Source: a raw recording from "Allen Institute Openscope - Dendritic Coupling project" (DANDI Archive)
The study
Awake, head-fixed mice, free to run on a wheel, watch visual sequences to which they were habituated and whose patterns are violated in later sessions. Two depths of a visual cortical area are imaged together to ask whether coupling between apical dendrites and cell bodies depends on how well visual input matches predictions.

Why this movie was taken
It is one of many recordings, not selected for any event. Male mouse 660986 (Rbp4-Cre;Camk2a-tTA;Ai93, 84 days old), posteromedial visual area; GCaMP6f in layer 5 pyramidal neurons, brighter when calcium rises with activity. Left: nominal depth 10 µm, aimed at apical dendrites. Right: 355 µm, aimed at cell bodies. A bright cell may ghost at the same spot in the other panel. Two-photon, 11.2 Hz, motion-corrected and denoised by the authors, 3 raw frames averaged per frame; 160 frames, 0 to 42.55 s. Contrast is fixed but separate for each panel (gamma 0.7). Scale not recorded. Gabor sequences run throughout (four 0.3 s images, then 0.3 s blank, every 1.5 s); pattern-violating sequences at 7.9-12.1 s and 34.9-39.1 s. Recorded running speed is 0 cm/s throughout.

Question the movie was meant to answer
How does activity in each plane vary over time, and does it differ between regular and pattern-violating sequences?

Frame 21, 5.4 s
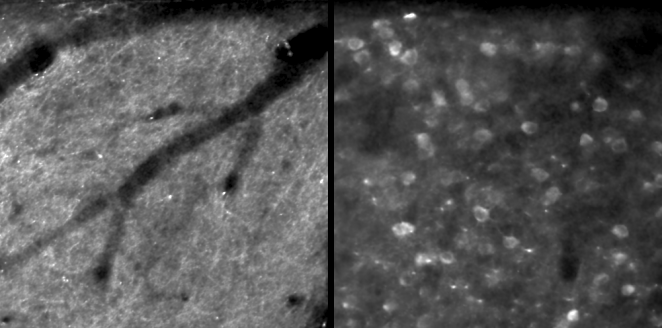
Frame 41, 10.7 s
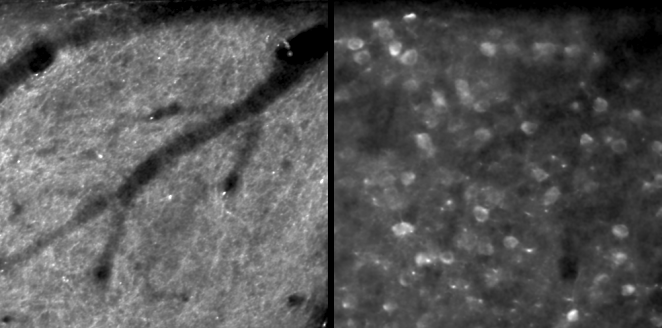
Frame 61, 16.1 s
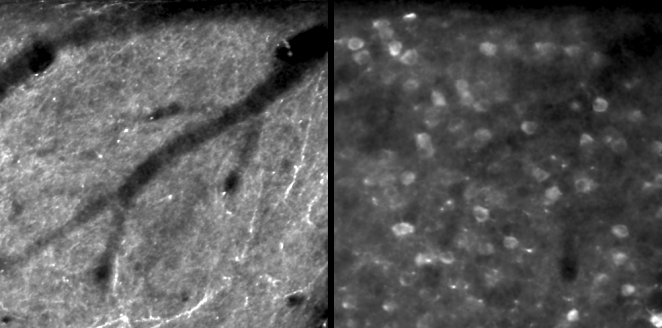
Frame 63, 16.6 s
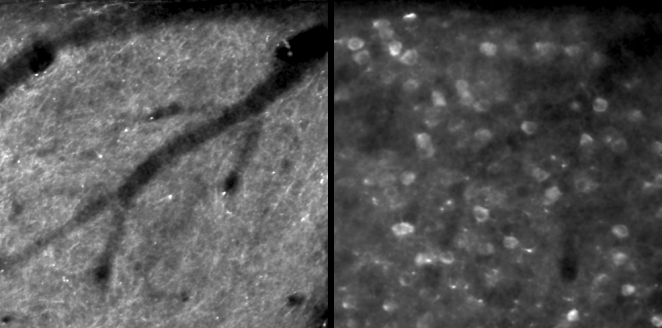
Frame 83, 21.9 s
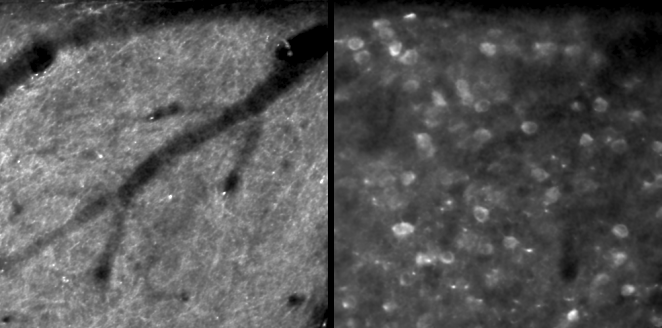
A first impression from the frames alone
Tuft events seem to start in the same part of the 1.5 s sequence, in both regular and violating blocks. The block onsets (7.9 and 34.9 s) are exactly 18 cycles of 1.5 s apart, so the sequence phase can be estimated if each block starts with a sequence. The six multi-branch tuft events noted at about 15.8, 28.1, 31.0, 33.7, 37.2 and 38.3 s then begin about 0.4, 0.7, 0.6, 0.3, 0.8 and 0.4 s after a sequence start, which is within one third of the cycle. The smaller branch events at 0.8, 8.3, 11.2 and 14.7 s also fall there (about 0.4, 0.4, 0.3 and 0.8 s), while those at 27.0 and 34.8 s do not. With some GCaMP6f lag, this would point to drive by the early images that succeeds on only a few cycles, gated by slow state. The notes treated these events as unrelated to the stimulus. The window was chosen after seeing the times, the step is 0.27 s and events are few.

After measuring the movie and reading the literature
Background glow, not dendrite bursts, follows picture sequence
Dendrite bursts that seemed to line up with a repeating 1.5-second picture sequence did so only weakly, and not clearly in two further recordings, while the diffuse glow of the tissue rose and fell with the sequence in three of four such recordings and in neither of two natural-film recordings.

The decisive test, the full session at the raw frame rate with logged image onsets, cannot be run here. On the clips available, the claimed clustering of tuft events did not clearly repeat.

Layer 5 apical tufts in this resting mouse light up rarely. The events are genuine: sharp, branching, and visible in single frames. The first reader thought they begin in one third of the 1.5 s sequence. The reader's ten in-window events give p = 0.003, but adding the two exceptions the reader named gives p = 0.07. Automatic detection puts 10 of 15 events in the window (p = 0.17), and a second detector gives p = 0.42. The four largest all fall in it (p = 0.08). In the same mouse eight days later 9 of 21 events do so (p = 0.65), and in another mouse 14 of 29 (p = 0.34). Directional tests lean the same way in this clip and partly in the second mouse, but the two replicates together do not reach significance at any of seven thresholds. Loose locking, with 0.35 s jitter, would usually be missed.

What does follow the sequence is the diffuse tissue signal. With event pixels masked, it is locked in 3 of 4 Gabor recordings and in 0 of 2 natural-film recordings from the same mice. It peaks about 0.6-0.8 s after the first image. Image shifts are under 0.2 px in the locked recordings, and removing them leaves locking in 5 of 6 panels; this clip's deep panel falls to p = 0.14. The fourth Gabor recording is negative, but heavier smoothing halves its sensitivity. Amplitude scales with tissue brightness, against additive screen light; blood volume, depth change and bleed between panels remain untested.

Tuft events also accompany slower swings. Tissue more than 20 px away is brighter at events than at the same phase of other cycles in 4 of 5 recordings, including both natural films; the fifth gives p = 0.09, and this clip's deep plane p = 0.19. That is association, not gating.

Could processing make this? The movies are motion-corrected, denoised by the authors, averaged three frames at a time and clipped to 40-50 s. Denoising can spread signal between pixels and so inflate the tuft-to-tissue association; averaging limits timing to 0.27-0.32 s. Neither should create a 1.5 s rhythm only with Gabors. The short excerpt and few events readily produce apparent clustering.

The result is mostly expected: stimulus-aligned dendritic and somatic signals to this sequence were described earlier (PMC10192216; PMC10860604, caption), and visually reliable neuropil is known in V1 (PMC5519560). No paper on this dandiset was found.

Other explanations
1. Early images trigger tuft events on permissive cycles (about 15%). For: 4 of 4 largest events in main are in the window; directional tests in main p = 0.008-0.035; other3 alone p = 0.012-0.034 at three of seven thresholds. Against: unbiased tests in main p = 0.05-0.20; same mouse 8 days later (other6) 9 of 21 events, directional p = 0.30-0.63; the two replicates pooled p = 0.057-0.46.
2. Event timing wholly independent of the sequence; clustering by chance and selection (about 20%). For: results above. Against: bulk tissue is locked, so some bias is expected; directional tests lean the same way in main and other3.
The best explanation and rivals 1-2 are exclusive readings of event timing. Rivals 3-5 concern the bulk signal.
3. Screen-light leak (about 5%). Against: amplitude rises with tissue brightness (main left 1.7 to 15.2 units). The darkest pixels are near the display floor, so the vessel control is imperfect.
4. Motion, depth change or blood volume (about 10% for most of the bulk signal). For: multiplicative scaling is also what these predict; sharpness is locked in some panels (main L p = 0.006, R p = 0.04; other3 L and other6 R p < 0.001), which activity or focus could cause; one shift axis in other3 L is locked (p = 0.02). Against: frame-wide shifts in the three locked movies are under 0.2 px, and 11 of 12 shift traces there are not locked. Depth and haemodynamics could not be tested.
5. Cross-panel bleed could make the two planes resemble each other; not separated, so no claim of independent locking of the two planes is made.

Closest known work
Nearest: PMC10192216 (passages opened), data paper for the earlier dataset: same 1.5 s A-B-C-D-gray sequence; somatic and dendritic ROIs showed clear responses to Gabor stimuli and traces align with stimulus onset and offset. Same kind of locking; passages read do not treat phase of single tuft-wide events or slow state.
PMC10860604 (passages opened): sequence-averaged traces by plane, L5 dendrites and somata; same limits.
PMC5519560 (passages opened): V1 layer 2/3 neuropil responds to gratings more reliably than cells, with coherent fluctuations over at least 200 um. Resembles a reliable bulk with unreliable single events; differs in layer, area and stimulus.
PMC6974354 (passages opened): sparse L5 tufts in V1, mostly widespread correlated transients, mean tuft activity raised by gratings and locomotion; no sequence phase.
PMC11023696 (abstract only): visual oscillation entrains vasomotion at 0.25 Hz; a lead for the vascular rival.
Left as new: the PM recordings themselves, and the same-phase comparison linking tuft events to diffuse signal; no new principle.

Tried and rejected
Rigid circular shift as the phase null: rejected, it leaves R nearly unchanged; independent random phases and off-period folding used instead. Hand-trimmed event lists (pooled three-movie V-test p = 0.011, including the movie that set the phase; other3 p = 0.03) were replaced by automatic lists for the main claims. One NMF run failed and was redone; one combined motion script returned nothing and was redone. other2 is a weak negative because of its running mean. Regular versus violating sequences not compared: two blocks, six sequences. Needed but not runnable here: raw 11.2 Hz full session, image-onset table, grey-screen periods, pupil or face state, haemodynamic control.

